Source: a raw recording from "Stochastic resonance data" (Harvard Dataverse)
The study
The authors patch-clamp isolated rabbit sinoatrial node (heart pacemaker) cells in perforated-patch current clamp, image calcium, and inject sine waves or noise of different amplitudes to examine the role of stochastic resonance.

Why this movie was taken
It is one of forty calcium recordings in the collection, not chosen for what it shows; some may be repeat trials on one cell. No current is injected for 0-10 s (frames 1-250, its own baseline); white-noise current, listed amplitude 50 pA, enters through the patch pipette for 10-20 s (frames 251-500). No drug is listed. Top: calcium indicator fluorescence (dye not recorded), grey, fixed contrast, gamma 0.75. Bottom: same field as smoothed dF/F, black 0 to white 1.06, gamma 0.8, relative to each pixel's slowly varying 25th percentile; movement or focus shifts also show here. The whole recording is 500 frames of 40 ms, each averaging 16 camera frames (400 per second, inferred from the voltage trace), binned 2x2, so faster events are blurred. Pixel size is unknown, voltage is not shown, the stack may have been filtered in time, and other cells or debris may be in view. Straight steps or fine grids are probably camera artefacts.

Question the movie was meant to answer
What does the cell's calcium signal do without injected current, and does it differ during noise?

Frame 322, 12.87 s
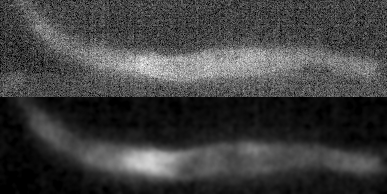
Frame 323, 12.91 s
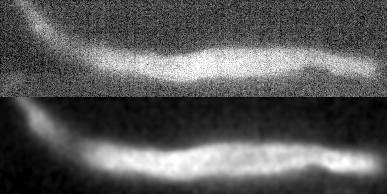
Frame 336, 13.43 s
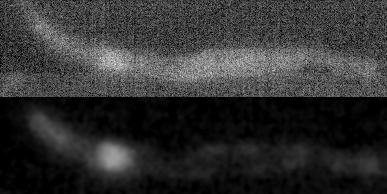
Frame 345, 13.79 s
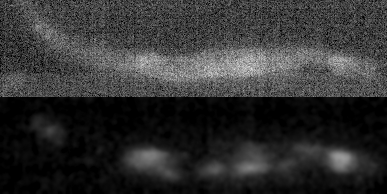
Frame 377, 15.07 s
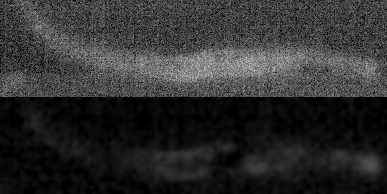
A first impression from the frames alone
Consecutive failed releases use complementary parts of the cell. Seen: at 13.43 s calcium is concentrated in the arm and its base while the body and far end are only faintly raised. The next attempt (13.71-13.79 s) is made of foci in the near body, mid-body and far end, and the base that was strong is now dark. Established: released sites become refractory and their store needs refilling. Inference: after a failed beat the cell may split into out-of-phase release domains that cannot sum into one large depolarisation, which would help explain why five attempts failed in a row. A full beat would normally re-align them. Noise may have helped start this, but that is not shown.

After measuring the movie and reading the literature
Two failed heartbeats used mostly different cell regions
In one heart pacemaker cell, two failed beats in a row released calcium from mostly different regions, but this was clear for only one of four successive pairs, and although spots that had just released calcium did respond less within the same beat, it is not shown that this lasts long enough to explain the switch.

What cannot be tested comes first: there is no voltage and no store-calcium signal, so why the beats failed, and whether release sites were refractory or empty, is inference. One test also went against my earlier draft: the 0.44-0.5 s recovery time I gave was circular and is withdrawn.

A sinoatrial cell beats when local calcium releases build up and tip the membrane into an action potential. Between 12.9 and 15.1 s this cell missed several beats. The first reader saw the first two failed attempts as complementary.

That is partly right, for 1 of 4 successive failed pairs in one cell. The arm falls from 0.49 to 0.05 dF/F and the arm-body junction from 0.40 to 0.07, while the mid-body rises from 0.12 to 0.20 and the far end from 0.13 to 0.17; noise is about 0.02. But the near body starts the first failure (frame 332) and fires in the second (0.25, 0.21), and the far tip fired first time too. The quoted still, late in the first failure, exaggerates the split. The map correlation, about -0.5, is not significant against shifted maps (P = 0.11-0.15). The next pairs have r near -0.2, 0 and 0. Event-order shuffling gives P = 0.035 from four pairs.

Could local recovery explain it? Within a beat, sites that release early add less to the following transient in 28 of 29 full beats (pooled r = -0.68, in raw fluorescence too), although a control against the previous beat was also slightly negative (-0.18). With only full beats counted, the deficit is seen at gaps up to 6 frames (0.24 s) and not at 7-12 frames (7-10 frames rest on one beat each). The two failures are 8-14 frames apart locally. Spontaneous release may recover more slowly than beat-driven release, and sites active latest in the first failure were weakest in the second (rho = -0.60, P = 0.07), but that is a lead. I put recovery at about 45% and chance at about 40%.

The claim that out-of-phase domains keep the cell from firing is not supported. A failure with nearly the first one's map (r = 0.88) was followed directly by a full beat, and only 1 of 5 failure-to-full-beat transitions is clearly inverse (mean r = 0.02).

Clear complementarity appears in 0 of 5 other movies: 609 has a weak uncorrected bias (P = 0.044), 606 none, 611 only dim events, and 615 and 637 no failures.

Nearest known is PMC8063038, missed beats after failed local-release build-up. What remains new is one description. Frame averaging and smoothing blur the edges but cannot move signal from arm to body.

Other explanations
1) Chance difference between two partial releases: about 40%. For: map-shift P = 0.11-0.15, 1 of 4 pairs, positive F2-F4 and F3-F5. Against: order-shuffle P = 0.035 (4 pairs only).
2) Stable out-of-phase domains that sustain failure (reader's mechanism): about 3%. Against: near body in both; F4 nearly uniform; failure-to-next-full-beat r averages 0.02 over 5 cases vs 0.03 for other pairs (-0.01, -0.65, 0.31, 0.35, 0.11), so 1 of 5 is clearly inverse; failure 473 recovered at once. Its key test, voltage, cannot be run.
3) Membrane or injected current shapes the attempts: about 10% for the spatial pattern, but at least as likely as calcium for the run of failures. Current should spread evenly in so small a cell (inference).
4) Artefact of display or processing: about 2%. The maps are visible in the raw panel; signals are below 0.55 of a 1.06 ceiling. Smoothing, 40 ms frame averaging and possible depositor filtering blur edges and onset order but cannot move signal from arm to body. The single 13.43 s still (excerpting) did exaggerate the split.

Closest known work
Nearest: PMC8063038 (opened, passages): guinea-pig dormant SAN cells, missed AP ignitions preceded by failed escalation of the LCR ensemble. Same: failed beats with failed local build-up. Differs: cAMP, no region-by-region comparison in the passages read. What is left as new: one description of two successive failures using mostly different regions.
PMC3695077 (opened, passages): rabbit SAN 2D imaging, LCR synchrony varies; store depletion interrupts LCRs and refilling times them. Differs: whole-cell ensemble, no complementarity.
PMC5562330 (opened, passages): model; faster pumping gives more synchronous attainment of release threshold across SR locations. Differs: simulation.
PMC5796647 (abstract only): ventricular refractoriness and late release from sites that did not activate at first; close to the within-beat result. 
PMC13174630 (opened in part): source; noise enlarges LCRs.

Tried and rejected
Percentile-subtracted maps: same r (-0.51, P = 0.15). All-event recovery curve (0.31 at 7-8, 0.42 at 9-10, 0.88 at 11-12 frames): withdrawn as evidence because circular, and not reproduced with full beats only. Carry-over to next full beat: none on average. Pre-upstroke start maps repeat rather than alternate (successive r 0.47 vs 0.29). Successive full beats r -0.18 vs 0.01, not tested. 606 lag autocorrelation includes full beats, not used. 597 and 587 not opened (limit of five).

